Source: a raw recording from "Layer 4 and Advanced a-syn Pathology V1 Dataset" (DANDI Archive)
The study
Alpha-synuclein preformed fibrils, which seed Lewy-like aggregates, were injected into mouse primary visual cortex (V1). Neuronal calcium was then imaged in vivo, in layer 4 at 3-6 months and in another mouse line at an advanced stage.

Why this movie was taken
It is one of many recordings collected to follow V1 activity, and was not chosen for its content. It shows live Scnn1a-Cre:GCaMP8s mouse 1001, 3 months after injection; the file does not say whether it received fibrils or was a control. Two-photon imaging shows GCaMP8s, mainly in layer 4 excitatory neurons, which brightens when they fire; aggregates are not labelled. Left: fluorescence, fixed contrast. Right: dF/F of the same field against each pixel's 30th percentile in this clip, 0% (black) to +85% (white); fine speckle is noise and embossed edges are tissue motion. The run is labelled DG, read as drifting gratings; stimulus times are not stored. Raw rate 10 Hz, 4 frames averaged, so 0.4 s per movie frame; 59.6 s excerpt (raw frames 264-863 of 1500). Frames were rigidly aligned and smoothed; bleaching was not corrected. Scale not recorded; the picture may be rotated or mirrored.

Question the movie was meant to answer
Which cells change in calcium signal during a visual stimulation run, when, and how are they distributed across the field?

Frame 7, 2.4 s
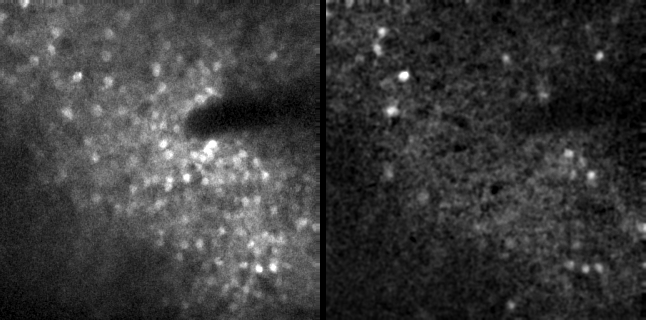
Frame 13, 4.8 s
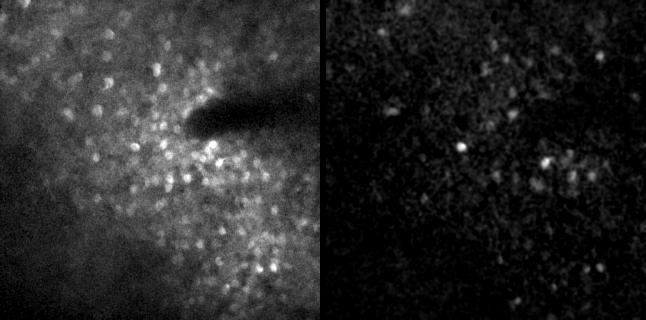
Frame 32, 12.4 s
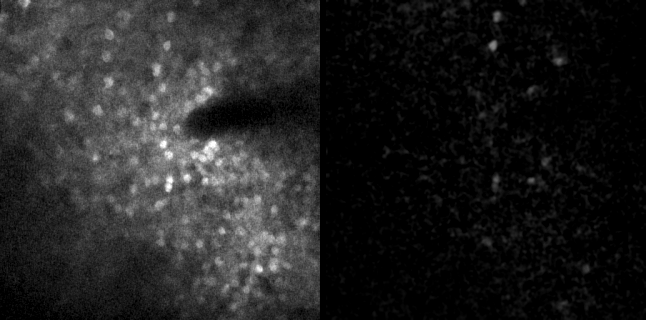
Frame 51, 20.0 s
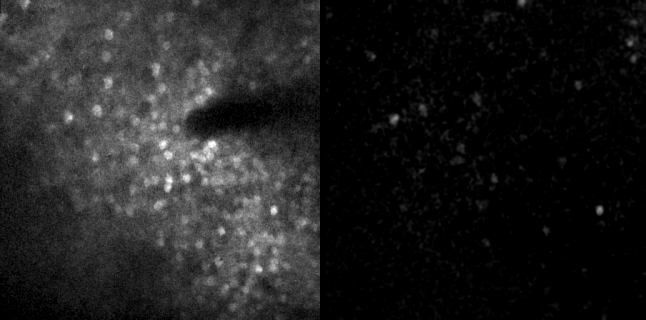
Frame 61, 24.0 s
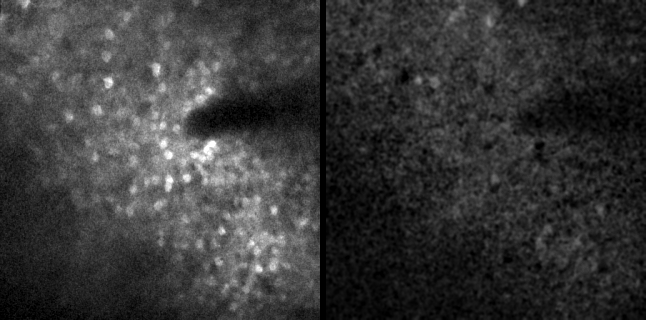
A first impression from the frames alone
The strongest solo neuron is a dark non-joiner in the early surges and fires mostly in troughs. Frames: matching soma position across the close-ups, the neuron that fires almost alone at 44.4-48 s and 56.4-59.6 s appears to be a dark disc at 1.6-3.2, 25.2, 32.0 and 35.2 s, when shared input is high. It is raised at 10.0 s, when shared input is weak. The notes treat it only as decoupled, but the sign looks closer to opposed. Inference: it may be inhibited during early shared input, have opposite tuning, or be coupled to another brain state. Caveats: 25.2 s has focus shift. A high 30th-percentile baseline can darken a disc. The cell stays moderately raised in the surges at 48-51 and 57 s, so the opposition is not constant.

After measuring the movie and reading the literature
A loosely coupled neuron, not shown to be opposed
A nerve cell that looked switched off whenever its neighbours lit up is mainly just weakly tied to them: its measured light did not fall in any of six shared bursts checked, although a small dip hidden under background haze in one burst cannot be excluded.

The first reader saw a neuron below and left of the vessel tip that turns into a black disc when the field brightens, then fires almost alone later, and suggested that it opposes its neighbours.

What could not be tested comes first: stimulus times and running are not stored, and only 600 of 1500 raw frames are in the clip, so inhibition, tuning and brain state cannot be separated.

The disc and the bright neuron are one soma. On the dF/F panel it was the darkest of 242 somata in five of five early windows. That part stands.

Opposition is not shown. With the display curve undone, the soma's own light fell in none of six surge onsets; it rose by 4 to 58 counts. Its raw signal correlates positively with local neuropil, and after neuropil subtraction the zero-lag correlation is indistinguishable from zero. That meets the reader's own refuting condition of 'rising with, or independent of' the surges.

The black look has an ordinary source. The soma rests at twice its surround, so equal haze is a smaller percentage, and the panel cuts off at its 30th percentile. But this is not the whole story: most other bright cells gained more. Unchanged firing fits only if little haze enters this soma mask. With a 0.7 haze factor, one of six onsets (24 s) shows a dip of 19 ± 7 counts, the lowest in the field; two later onsets rise by 25 and 40. Defocus may contribute at 24 s, although the touching soma brightens then.

How blind is the test? It found suppression of 10 counts in 98 of 100 quiet synthetic cells, but on this active cell would miss 20 counts. Occasional suppression therefore remains possible, at about 15%.

'Mostly in troughs' is also too strong. It stands out at 44-48 s, but a fifth of its summed dF/F lies in the lowest third of shared input, less than under any shifted control; a typical neighbour puts 6% there. It is looser than the field, not reversed.

One lead remains: its subtracted signal is low about 4 s after shared activity, in 1 of 212 cells here and 0 of 1064 in five other movies. It came from scanning lags in one chosen cell.

Active, weakly coupled cells occur in four of five other movies; this cell's field was not imaged again in those opened. Soloists are established in visual cortex, nearest PMC13171287. No source paper was found, and nothing ties the cell to alpha-synuclein. Inference: an ordinary soloist, made to look opposed largely by its bright baseline and the display.

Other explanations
1. True suppression in one or more early surges, 15%. For: neuropil-subtracted dip at 24 s (1 of 6 onsets beyond 2 s.e., lowest of 242), same sign at 35.2 s. My whole-trace test cannot exclude it: on this active cell, taking away a further 30 counts per surge gave only r=-0.24, z=-1.3, and z below -2 needed about 60. Against: no raw fall; sign depends on subtraction factor; it joins at 36-38 and 56.8 s. 
2. Opposite tuning or slow alternation, 10%. For: after subtraction r=-0.51 with neuropil 3.6 s earlier (no shift as low by max-statistic; lowest of 242), in 1 of 212 cells here and 0 of 1064 elsewhere. Against: found by scanning lags in a preselected cell, few surges; -0.25 in frames 15-110. Needs stimulus times, which are not stored. 
3. Brain-state coupling or other, 5%: no behaviour recorded, cannot tell. 
Contributor, not exclusive: focus shift at 24-25.6 s (about 30%). Local sharpness falls about 20% there, and other high-contrast cells' lower-quartile soma-minus-ring signal is 0.92 of median against 0.70 for this cell. Against it as sole cause: the touching upper soma rises 48 counts, and 32.0 s darkens with little sharpness loss. 
Two different somata confused: rejected.

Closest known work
Nearest: PMC13171287 (opened, passages): macaque V1/V4 electrode recordings. Same: neurons range from strongly coupled 'choristers' to weakly coupled 'soloists', and some change coupling with condition. Differs: species, spikes, known task and state. It cites Okun et al. 2015 as origin (not opened).
PMC7224697 (opened, passages): model tested on Allen Brain Observatory calcium imaging, population coupling from dF/F after neuropil removal. Same: weak coupling measured by calcium imaging. Differs: about plasticity.
PMC5030095 (opened, passages): mouse V1 layer 2/3 and 4 excitatory cells, context-dependent running responses; bears on the state rival only.
PMC8643497 (opened, passages): striatal fibril seeding, S1 layer 2/3, raised whisking-related correlation; no opposed single cell in the passages read.
Left as new: nothing established; only the untested delayed alternation of one cell.

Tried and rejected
Soma swap (rejected). Lateral motion (at most 0.6 px). Baselines at 5th, 10th, 30th percentile: the ring-relative deficit stays among the lowest 0.4% but the soma's own change is positive. Neuropil factors 0 to 1: zero-lag r changes sign, never significantly negative. Trough preference by active frames: none (shared input 13.3 active, 9.2 otherwise). Positive control, added after review: in a quiet synthetic soma the opposition test caught 10 counts of suppression in 98 of 100 runs and flagged 2 of 100 with none; on this real, active cell it misses 20 counts. So the 0 of 1276 is informative for quiet cells and weak for active ones.
NOT RUN: all 1500 raw frames (only 600 in the clip), stimulus or running alignment, true focus correction.
PROCESSING: 4-frame averaging hides events under 0.4 s but cannot make a disc. The per-clip 30th percentile baseline and the cut at 0% do create much of the black look; 8-bit saturation (15% of this soma's pixels over the clip) hides rises in late surges, so the right panel was used there. Excerpting leaves few surges.

